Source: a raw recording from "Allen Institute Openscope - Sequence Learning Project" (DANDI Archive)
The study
Head-fixed mice passively watched three 2 s natural movie clips (A, B, C) while a multi-plane two-photon microscope imaged four visual cortical areas at two depths each. Random-order sessions came before and after training with the fixed sequence A-B-C. The project asks whether cortical neurons come to predict a learned sequence, and whether this is common to several areas.

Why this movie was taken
It is one excerpt of many, not chosen for its content: A-B-C repeats 439-449 of 500, 44 min into a training session, with two earlier training sessions on record. Awake male mouse 695164 (143 days; Cux2-CreERT2;Camk2a-tTA;Ai93) expresses GCaMP6f, brighter when a cell fires, in upper-layer excitatory neurons. Primary visual cortex, 243 µm deep. Left: fluorescence, fixed contrast. Right: dF/F against each pixel's median in this clip, 0% black to +86% white, extra smoothing; flickering speckle is noise. 142 frames, about 0.42 s apart, 0-59.32 s; each averages 4 raw frames, so fast timing is blurred. Pixels 1.21 µm. C starts at 0.8 s, A at 2.8 s, B at 4.8 s, each repeating about every 6 s without gaps. Mean running is about 0, or 1 cm/s in 30-33 and 36-39 s. Motion-corrected by the authors; bleaching uncorrected.

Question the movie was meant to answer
Which cells, if any, change in brightness during the repeated sequence, when, and is there any consistent relation to particular clips?

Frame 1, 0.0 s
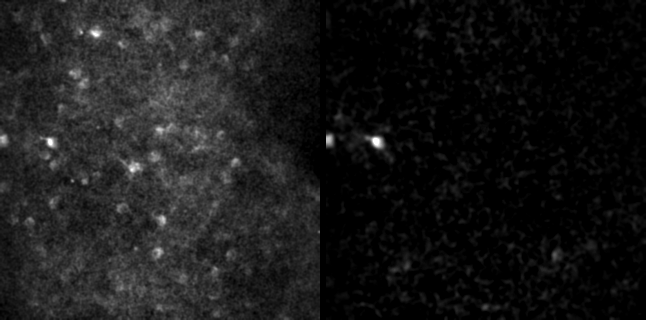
These are upper-layer excitatory neurons of primary visual cortex, about 243 µm down, in an awake mouse that is nearly still. They receive thalamic drive, largely relayed through layer 4, along with input from neighbouring neurons and feedback from higher visual areas. When a neuron spikes, calcium enters and binds GCaMP6f, which brightens quickly and fades over several hundred milliseconds, so the signal is a delayed, smoothed report of firing. In other recordings from this layer, natural movies drive sparse, selective responses. The experiment asks whether, after hundreds of A-B-C repeats, some cells fire reliably at particular points in the sequence, or even ahead of an expected clip.

Activity is sparse now, about 1.2 s into clip B. Only two neurons stand clearly above their clip median, one at the left margin of the field and a stronger one a short way inward, whose signal extends into a short process, probably a proximal dendrite. Many other somata are visible but show no clear rise. Several are bright without a dF/F signal, so their brightness reflects steady reporter level or sustained calcium rather than a new event. Both active cells could be responding to B, carrying over calcium from earlier firing, or firing spontaneously; only repeats can separate these.

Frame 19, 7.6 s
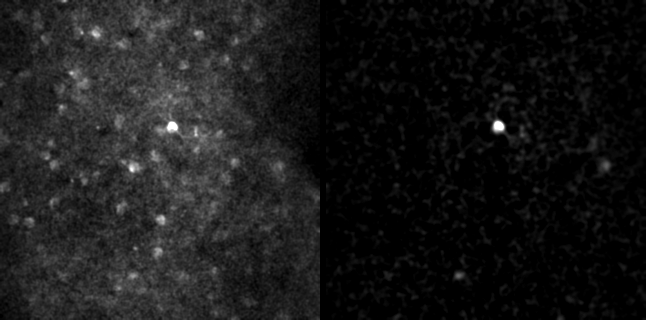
Activity passes among small, changing sets of neurons rather than rising across the population, consistent with sparse, selective firing. The strong inward cell from the start is silent by 1.3 s, fires again during A, strongest at 4.2 s, lingers weakly into B and is not active late in B at 6.3 s. That weakens a B-locked reading of its first event. The cell at the left margin strengthens to a peak about 1 s into C, dips, and rebounds at 2.9 s as A begins, so it probably fired repeatedly across all three clips. Two lower-right neurons light late in B at 0.4 s, one of them peaking as C begins.

A central neuron is now the brightest, 0.8 s into C, with a thin process lit, probably a dendrite. It was already active late in A at 4.2 s and strong 0.7-1.1 s into B, with a dip before C, so it probably fired several bouts and neither C drive nor anticipation of C explains them all. In the previous C a close neighbour, not this cell, was active. One lower neuron lights in A and more strongly at the B-C boundary at 6.7 s, so it is not clip-specific so far.

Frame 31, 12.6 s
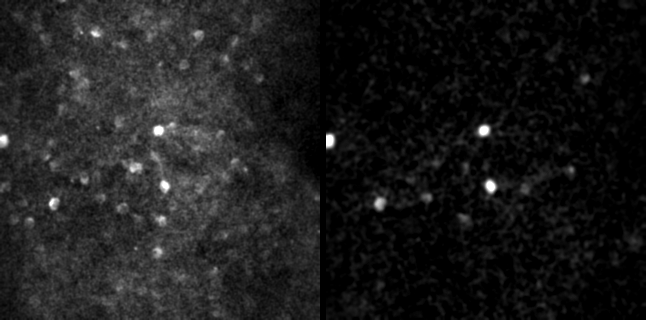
Firing stays sparse and passes from cell to cell, then recruits several neurons together at the end of B. The central neuron's calcium falls nearly to baseline by 8.4 s, as expected when a burst stops and GCaMP6f unbinds; late C is almost silent. That neuron fires again, more weakly, at 10.1 s, 1.3 s into A, close to where it began firing in the previous A, so its C response is not exclusive. Of two adjacent upper neurons, one is active then and the other at 11.8 s, in B, so close neighbours need not fire together.

At 12.6 s, near the B-C boundary, four cells stand out, including a close neighbour of the now-quiet central cell. The left-margin cell is faint at 11.8 s and then strong; at the start it was active from B through C, so a preference for late B into C is possible but needs more repeats. The joint firing could reflect shared drive from late B, anticipation of C, or a spontaneous network event.

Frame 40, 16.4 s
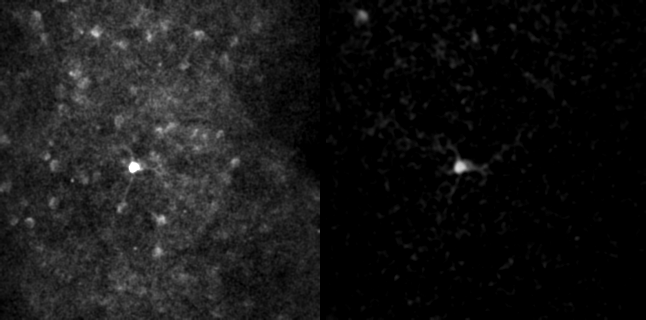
The burst of joint firing at the end of B breaks up during C into separate, partly renewed events. Of the two brightest central neurons at 12.6 s, the lower is quiet by 13.5 s, while the upper fades through 13.9 s, lights again at 14.7 s, just before A, and strengthens at 15.1 s. Its calcium probably reflects two bouts of firing, one near each clip boundary. The second rise began before A, so late-C drive, anticipation or spontaneous firing fits better than A drive alone.

The left-margin cell stays bright into C, dims at 14.3 s and recovers at 14.7-15.1 s before fading. That renewed firing weakens a clip preference. A far upper neuron, silent late in C, flares at 15.1 s, 0.3 s into A, as expected of a response to A onset.

After near silence at 16.0 s, another central neuron, already bright at rest, rises sharply within one frame step, 1.6 s into A. Several branching processes light with its soma, so it probably fired a strong burst, with back-propagating spikes opening calcium channels in its dendrites. Few other cells respond, arguing against a population-wide event.

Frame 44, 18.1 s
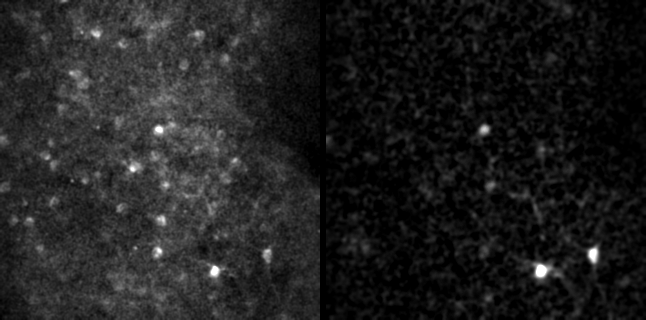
Activity passes to a new set of cells as A gives way to B at 16.8 s. The central neuron that burst late in A stops firing: its dendritic signal is gone by 16.8 s and the soma is near baseline by 17.2 s. Thin dendrites probably clear calcium faster than the soma, though their weak signal also sinks into noise sooner.

The upper central neuron, the cell that fired at the two previous clip boundaries, lights 0.4 s into B, peaks at 17.7 s and is fading by 18.1 s, as expected of a brief bout of firing. Two lower neurons then become the strongest, 1.3 s into B. One is faintly active from 17.2 s before its sharp rise, suggesting a few spikes and then a burst; the other rises within one frame step from low resting fluorescence. Both show short processes.

These staggered onsets could reflect cells tuned to successive features in B. The medial lower neuron also lit late in B at 0.4 s, a first recurrence, but the lateral one did not, and the intervening two B presentations left both quiet, so reliable B-locking is unsupported so far.

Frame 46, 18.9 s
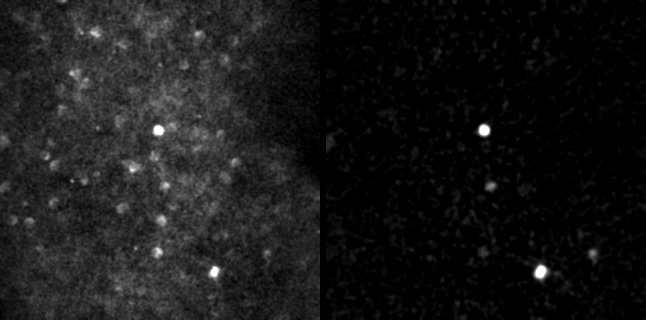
Firing peaks again near the end of B, then narrows to two neurons as C begins at 18.8 s. The upper central neuron, fading at 18.1 s, brightens strongly at 18.5 s, so its activity in B was not one brief bout: it probably fired again, harder. A neuron just below it rises with it but is mostly dim by 18.9 s, as expected after a few spikes. The lateral of the two lower neurons decays, so its burst has probably ended. Its neighbour does not decay at all across the boundary although its dendritic signal disappears, so it probably kept firing.

The diffuse signal between somata also drops about as C starts, probably because surrounding axons and dendrites became less active; resting cell bodies dim in proportion, so a shared field-wide change cannot be excluded.

The same two central neurons fired together near the end of B at 12.6 s. This recurrence hints at late-B drive, but 6.3 s showed little, and the strong signals began before C, so anticipation remains unproven.

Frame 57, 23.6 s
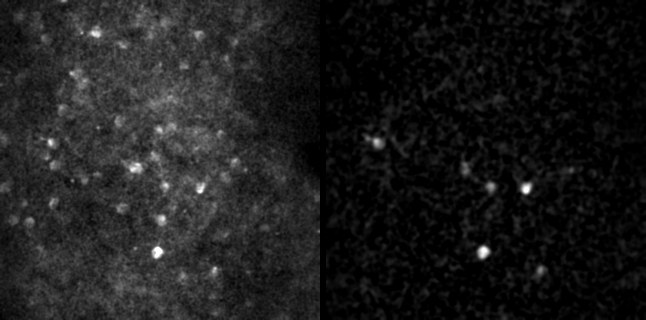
Firing drains away through C, then a different mix of neurons becomes active across A and into B, now 0.8 s old. The upper central neuron fades by 19.8 s and is at baseline by 20.6 s, as expected once its burst stops. A neuron right of centre is strong 1 s into C, silent by the end of C, and strong again now in B, so it is not specific to one clip. The medial lower neuron weakens, then partly rebounds just after A begins at 20.8 s; slow calcium decay alone cannot explain that, and the field-wide dip at 20.6 s is too small to, so it probably fired again.

The low central neuron is already active at 22.7 s, just before B, and then strengthens; the neuron that flashed beside the upper central cell at 18.5 s rises with it. Anticipation, late-A drive or spontaneous firing could explain this. The inward left neuron active in B at the start is lit again.

The field is quietest at 22.3 s, late in A, rather than late in C, where one cell was still fading. The upper central neuron, strong 0.9 s into the previous B, is now silent, which weakens reliable B-locking.

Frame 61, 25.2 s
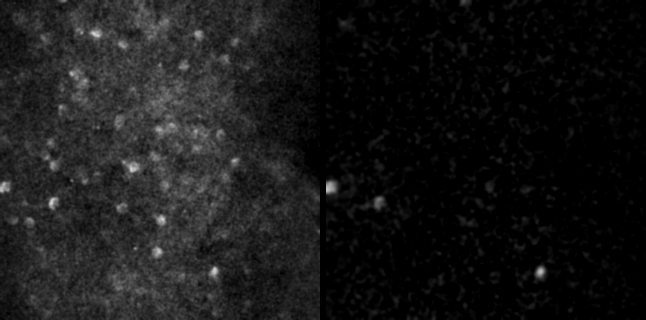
Firing passes quickly between cells through late B, then narrows to a few as C begins at 24.8 s. The low central and left neurons fade by 24.4 s, as expected after brief bouts. The medial lower neuron of 18.1 s climbs from faint to its peak over the same period, then decays, so it probably fired repeatedly before slowing. A central neuron flares at 24.4 s and is mostly dim one frame step later, suggesting a short burst. The right-of-centre neuron dips and partly rebounds, probably firing again.

Late B has now brought several cells up together at about 12.6, 18.5 and 24.4 s. The flaring central neuron took part all three times and the medial lower neuron in the last two, so shared late-B drive is more plausible, although the rest of the membership changes and 6.3 s showed little. The diffuse signal drops as C starts, as at 18.9 s, possibly because local axons and dendrites quieten.

A second left-margin cell, about 55 µm from the one active at 12.6 s, is first evident from 24.4 s and strong at 25.2 s. It is a different neuron, so its rise adds no repeat to the earlier cell's boundary activity.

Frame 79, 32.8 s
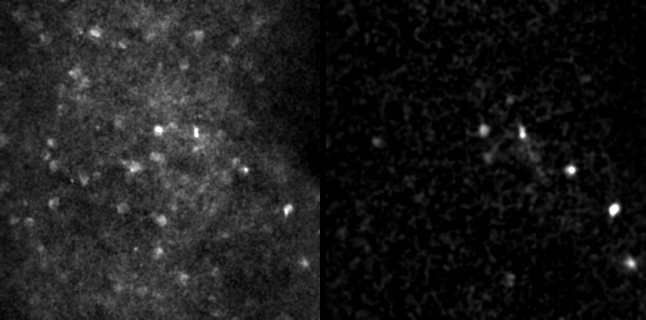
Firing drains away late in C, passes through small changing groups in A and B, then recruits several mostly right-sided neurons as the next C gives way to A at 32.8 s. The second left-margin cell is near baseline by 26.5 s. Its inward neighbour nearly fades by 26.5 s and then fires again across A onset. In A, single cells follow: the far upper neuron of 15.1 s flares 0.5 s in at 27.3 s, again early in A, and an upper-left neuron 1 s in. A left neuron starts late in A, peaks in early B and is joined briefly by the far upper neuron, so that cell is not exclusive to A.

Late B at 30.3 s brings only modest signals, weakening reliable late-B drive, though the first left-margin cell rises across B-C at 30.7-31.1 s, as at 12.6 s. The inward left neuron is strong 1.2 s into C. Membership on the right turns over: two neurons bright at 31.6 s are dim by 32.8 s, when others blaze. One narrow central neuron strengthens between them and shows a faint process, probably a dendrite.

Slow running and accompanying arousal could raise excitability, as in other V1 recordings; C-A drive, anticipation or spontaneous firing remain possible.

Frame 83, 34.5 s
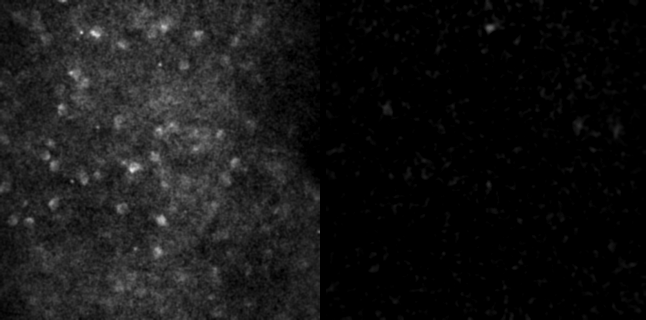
Firing drains out of the right-sided group as A proceeds, and near-silence follows a relay of brief single-cell events. The narrow central neuron and its process fade almost completely within one frame step, while the right-sided somata decay until about 33.7 s, as expected if their bursts ended around the C-A boundary.

The far upper neuron peaks 0.4 s into A and leaves a faint tail. It also flared 0.3 s into A at 15.1 s and 0.5 s into A at 27.3 s, so an early-A preference is emerging in this cell, though it missed some repeats. A lower-left neuron builds to 33.7 s, then fades. A lower central neuron flares only at 33.7 s, and an upper-left one at 34.1 s, each probably firing a short burst. These staggered onsets could reflect tuning to successive features of A, or spontaneous firing.

At 34.5 s, 1.7 s into A, no central neuron repeats the strong burst seen 1.6 s into A at 16.4 s, weakening A-locking for that cell. The diffuse signal also drops; quieter local axons and dendrites or falling arousal after running are possible. Resting cell bodies keep their pattern, so a focus shift is unlikely.

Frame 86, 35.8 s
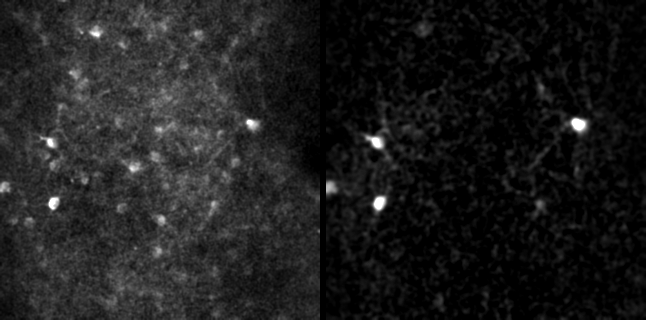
Firing restarts across the A-B boundary in one right-sided neuron, then recruits a separate group on the left midway through B. The right neuron, at most faint at 34.5 s, is intensely active at 34.9 s, with several long dendrites lit, so it probably fired a strong burst. B had begun only 0.1 s earlier and each frame blends several, so late-A drive, B onset or anticipation could explain it; the same cell lit more weakly 0.1 s into B at 10.9 s. Its dendritic signal is largely gone at 35.3 s while the soma stays bright, then returns faintly at 35.8 s as the soma reaches its peak, suggesting a second bout rather than slow decay alone. A bottom-edge neuron flares at 34.9 s, as it did near the A-B boundaries at 5.0 and 29.0 s.

By 35.8 s, 1 s into B, two left neurons rise abruptly, the upper with short processes. The upper is the inward cell that was strong mid-B at 0.0 and 24.0 s, but it also fires in other clips. The second left-margin cell joins more weakly, its second B or B-C event. Shared drive or a pre-running arousal shift could link these cells.

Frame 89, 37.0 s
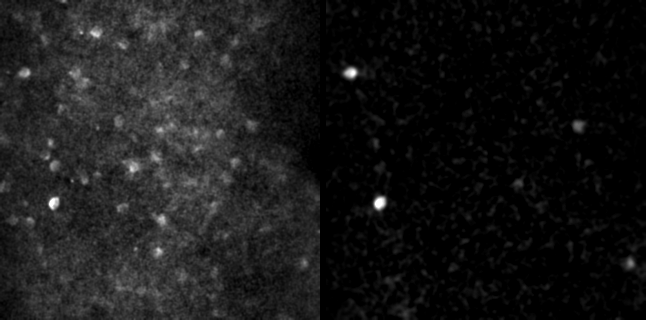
Firing drains from most of the mid-B group, but one neuron fires again and another joins as C begins at 36.8 s. The upper of the two left neurons loses most of its dendritic signal by 36.2 s, and its soma then fades steadily to near baseline. The right neuron also declines throughout, as expected once its burst ends and calcium is cleared. The left-margin cell is almost dark by 36.2 s, so its B-phase event was brief.

The lower left neuron instead dips sharply at 36.2 s and climbs through 36.6 and 37.0 s, so it probably fired a second bout spanning late B and C onset. An upper-left neuron, silent at 36.6 s, is strong at 37.0 s; frame averaging leaves late-B drive, C onset, anticipation and spontaneous firing all possible.

Late B recruits no larger group this time, further weakening reliable late-B drive. Slow running resumes around 36 s without broad recruitment, so running alone does not raise activity across the field.

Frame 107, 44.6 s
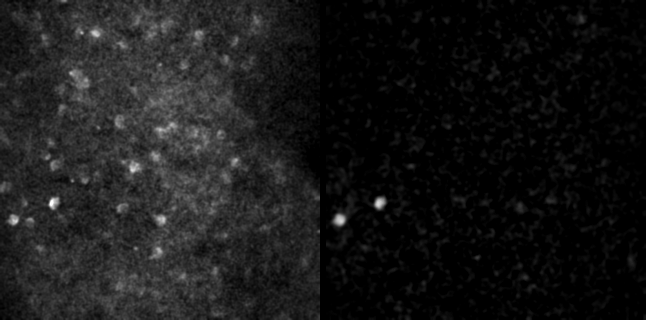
One left-sided neuron now dominates a sparse population, firing in repeated bouts while others join briefly. This lower left neuron stays bright 1.1 s into C, falls to a faint signal by 38.3 s, is intense again by 39.1 s, 0.3 s into A, halves by 40.4-40.8 s and reaches baseline by 41.7 s. It is strong once more at 43.3 s, 0.5 s into C, and weaker but still lit now, late in C. GCaMP6f decay cannot produce such rebounds, so it probably fired afresh each time.

This cell has now been active in the first half of C in four repeats, also at about 13 and 26 s, but its A and mid-B bouts argue against exclusivity; a generally high or fluctuating excitability could also explain them.

The far upper neuron flares again 0.3 s into A at 39.1 s, its fourth early-A event. The second left-margin cell peaks 0.9 s into B at 41.7 s, extending its B or B-C activity to three repeats. A lower central neuron follows, strongest late in B, and persists into C. Another left neuron lights just before A at 38.7 s and again now, a recurrence late in C.

The field is almost silent at 38.3 s despite slow running, again showing that running alone does not recruit it.

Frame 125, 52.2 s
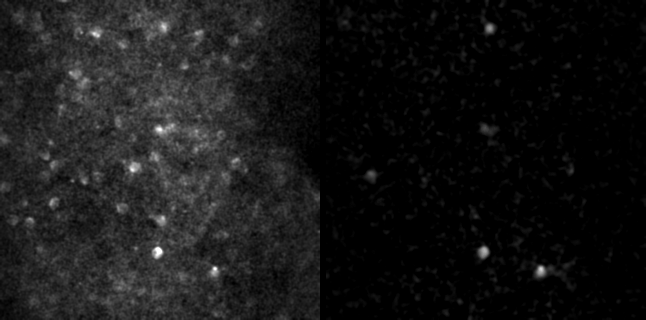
Firing passes through small, changing sets of neurons, with no clip recruiting the population. The lower left neuron that dominated earlier brightens afresh 0.2 s into A, stays lit 1.1 s in, dims early in B with one weak rebound and is quiet by 48.4 s. Its left neighbour is mostly dim by 45.0 s.

A central neuron lights just before B, peaks 0.3 s in and is gone by late B. The central neuron that dominated at 7.6 s is strong from 1.2 s into B and stays so 0.8 s into C. Its mid-B-to-C course, joined by the same low central neuron near C onset, repeats that of 5.5-7.6 s, though most repeats between lacked it. The second left-margin cell spans this boundary weakly, its fourth B-C event.

At 51.3 s, 0.5 s into A, the far upper neuron, the upper central neuron and a small right-sided neuron light together. This is the far upper cell's fifth early-A event, and the upper central cell joined it at 15.1 s too, so a small early-A group is plausible.

At 52.2 s two lower neurons are strong, one with a short dendrite-like process. They are the low central cell of 23.6 s and the medial lower cell of 18.1 s, so neither is B-specific. The late-A burst of 16.4 s does not recur.

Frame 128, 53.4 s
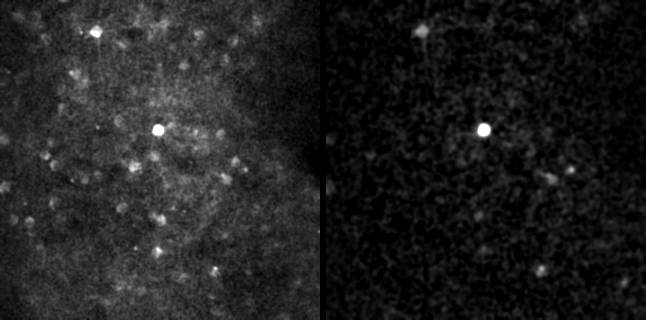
Firing shifts to a new set of neurons as A gives way to B at 52.8 s. The upper central neuron, active early in A, is near baseline at 52.6 s, strong 0.2 s into B and stronger still at 53.4 s, so it probably fired a sustained burst. B onset, late-A drive or anticipation could explain it. The same cell lit early in B at 17.2 s, but it was silent at this point in most other repeats; the central cell of 47.1 s is a different neuron.

The small right-sided neuron of 51.3 s begins rising again before B, peaks at 53.0 s and fades as its neighbour lights, so onsets are staggered. At 53.4 s an upper-left neuron flares with a long thin process, probably a dendrite invaded by spikes.

The two lower neurons dip sharply at 52.6 s. A drop over one frame step is compatible with GCaMP6f decay after firing stops, and the few-percent field-wide dip at that time is much too small to produce it. The low central one then rebounds and fades, and the medial lower one recovers later, so each probably fired again. The diffuse signal rises at 53.4 s, probably from more active local axons and dendrites.

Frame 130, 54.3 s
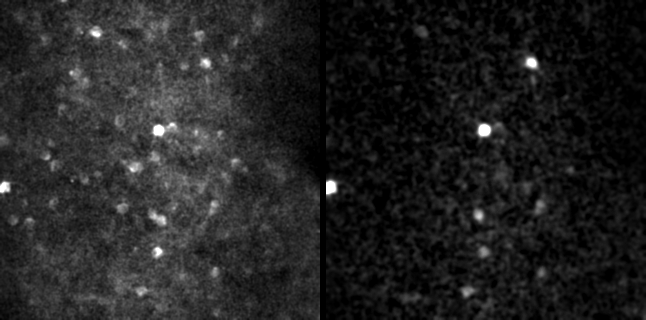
Firing moves to a new group through mid-B, led by the second left-margin cell, which goes from faint to intense within one frame step by 53.9 s, 1.1 s into B, and stays strong at 54.3 s. This neuron has now been active somewhere from mid-B to early C in five of the last six repeats (25.2, 35.8, 41.7, about 49 and now 53.9 s) and in no A presentation. It was silent in the earlier ones, so this is a real but unreliable bias toward B and the B-C boundary, and fixed order cannot separate B drive from anticipation of C. The first left-margin cell, which had rebounded in A, is at most weakly active.

The central neuron dips at 53.9 s and brightens again, probably a second burst; its close neighbour is brightest during that dip and fainter after it. An upper-right neuron climbs over two frames, gaining a faint process, probably a dendrite, while the upper-left neuron loses its dendritic signal first and its soma then dims, as expected after a burst. Several lower neurons join at 54.3 s, more weakly.

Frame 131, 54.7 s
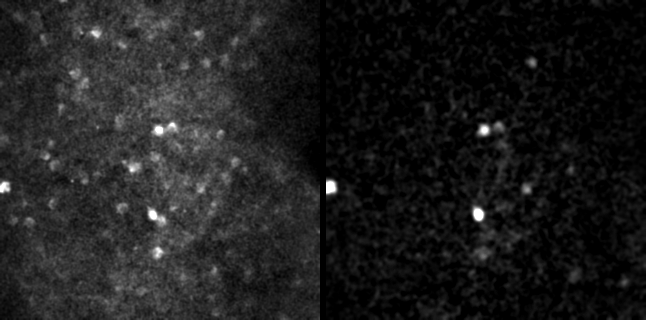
Firing narrows as B ends: one low central neuron takes over while most of the mid-B group quietens. That neuron is moderately active at 54.3 s and intense now, 1.9 s into B, so it probably fired a few spikes and then a stronger burst. Its rise began before C, which points to late-B drive, anticipation or spontaneous firing, although this averaged frame may include C onset. The soma touching it shows no clear rise, so the burst is not shared even with its closest neighbour.

The upper-right neuron loses its dendritic signal and most of its somatic signal in one frame step, as expected if its burst ended and calcium cleared. The central neuron dims but stays strong, while its close neighbour brightens slightly. The left-margin cell remains intense, so it probably fired throughout late B, extending its recurring preference. Several lower cells fade, and a right-of-centre one appears weakly. Late B again holds several active cells, but with staggered timing rather than one shared burst.

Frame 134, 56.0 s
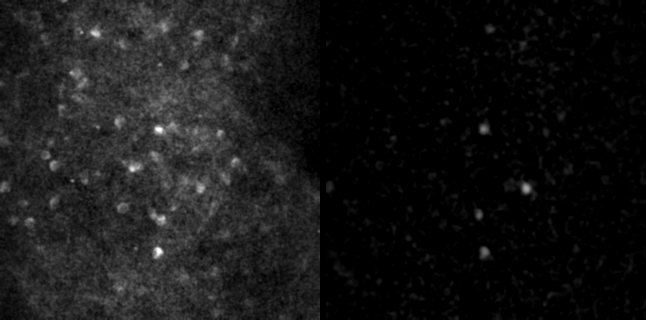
Firing moves out of the late-B group as C begins at 54.8 s, and a few other neurons take over. The left-margin cell fades steadily from 55.1 s and is almost dark by 56.0 s, while the low central neuron declines more slowly, as expected when bursts end near the boundary and calcium is cleared. The neuron below it climbs from faint in late B to intense 0.7 s into C, so it probably fired increasingly before slowing. A left neuron flares only at 55.5 s, suggesting a short burst.

The central neuron dims, rebounds and dims again. At 55.1 s its dip is not shared by the low central neuron, which stays intense, and the diffuse signal varies by only a few percent, so it probably did fire in separate bouts. The drop at 56.0 s is shared by several cells, as when their bursts end together.

The right-of-centre neuron instead stays strong at 56.0 s, so it is probably still firing, 1.2 s into C. It is the cell active about 1 s into C at 19.8 and 25.7-26.1 s, so this is its third such event, though its B activity argues against a C-specific response.

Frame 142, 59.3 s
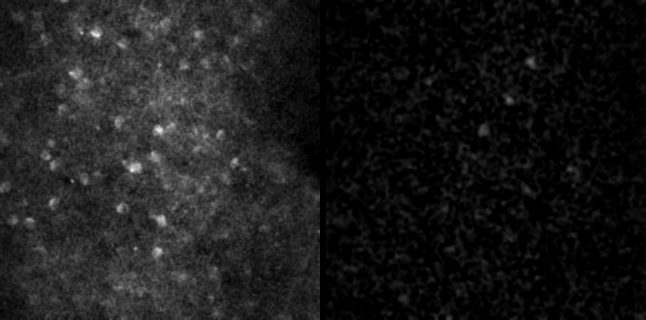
Firing drops to near silence late in C, then restarts in steps around A onset at 56.8 s. The central neuron bursts first, in the frame that begins at A onset, with the bright lower cell rising modestly and a small right-sided neuron weakly. One frame later, 0.4 s into A, its left neighbour and at least three upper cells are lit too, while the lower cell has dimmed. This opposite course makes a focus shift unlikely. Most are faint by 57.6 s, as GCaMP6f allows after a brief burst.

The far upper neuron is one of this group, its sixth early-A event in ten repeats, always 0.3-0.5 s after onset. That delay suits a visual response to the start of A, though fixed order cannot exclude an effect of the preceding C. The central neuron's earlier start could reflect late-C drive, A onset, anticipation or spontaneous firing.

The lower neuron modestly rebounds late in A. At 59.3 s, 0.5 s into B, the central neuron and one upper-right member of the A group are weakly active, so neither is clip-specific.

Across the repeats, the far upper neuron shows the clearest clip relation and the second left-margin cell a weaker B to B-C bias; most other followed cells fire inconsistently.

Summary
Upper-layer excitatory neurons of primary visual cortex combine visual drive relayed through layer 4 with local and feedback input; spiking admits calcium, which GCaMP6f reports with a slow fade. Here firing stayed sparse and passed among small, changing sets of cells, with no clip recruiting the whole population. Small groups fired together near the end of B (12.6, 18.5, 24.4 s), across C-A (31.6-32.8 s), in mid-B (35.8, 54.3 s) and early in A (51.3, 57.2 s). Near-silence came late in C (8.4, 38.3, 56.4 s) and at least as often in late A or at B onset (10.5, 16.8, 22.3, 34.5, 58.5 s). Strong bursts lit dendrites as well as somata (16.4, 34.9 s). One left-sided neuron fired repeated bouts across all three clips (25.7-47.5 s). Neighbours often fired independently. Slow running did not consistently recruit the field.

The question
Partly answered: many cells changed, most irregularly, but there are clip relations. A far upper neuron fired 0.3-0.5 s into A in six of ten presentations (15.1, 27.3, 33.2, 39.1, 51.3, 57.2 s) and rarely elsewhere (29.4, 55.5 s). In an excerpt of this mouse's first A-B-C session, the neuron at the matching position responded clearly early in eight of ten A presentations. The upper central neuron fired near A onset in four repeats (15.1, 32.8, 51.3, 56.8-57.2 s) but also in B and C. The left margin holds two neurons: one active from mid-B to early C in five repeats (25.2, 35.8, 41.7, about 49, 53.9 s) and never in A, the other around B-C in three (0.0-2.9, 11.8-15.6, 30.3-31.6 s), sometimes spilling into A. One central neuron flared late in B three times running (12.6, 18.5, 24.4 s), then stopped. The diffuse signal was 0.3-4.4% higher during B than in the following C and A in all ten repeats, and higher in eight of nine in the earlier session. Such variable single cells beside steadier neuropil fit other V1 work (PMC8397750, PMC5519560). Prediction cannot be tested: clip order is fixed, and averaging blurs onsets near boundaries.

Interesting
1. *An early-A neuron.* Its timing and its recurrence in another session suggest a response to the start of A, not random firing. Confidence: moderate to high for the relation, low on sensory versus predictive cause. Test: identify it in random-order sessions and ask whether it responds to A whatever clip comes before, and when A is omitted.

2. *Dendritic signal fades before somatic signal.* After the bursts at 16.4 and 34.9 s, processes dimmed within about 0.4 s while the soma stayed brighter. Small dendrites may clear calcium faster. Confidence: moderate for the observation, low for the cause, since weak signals sink into noise sooner. Test: full-rate imaging with matched signal levels, or a calcium-independent red marker.

3. *A highly active single cell.* One left-sided neuron fired bouts from 25.7 to 47.5 s in different clips and was quieter before and after; the cell at the matching position was also active in all clips in the earlier session. This suggests high or slowly changing excitability rather than visual tuning alone. Confidence: moderate that it fired repeatedly, low on mechanism. Test: model each cell's activity across repeats with clip time, pupil size and running, then look for leftover slow fluctuations; whole-cell recording could separate intrinsic from synaptic causes.

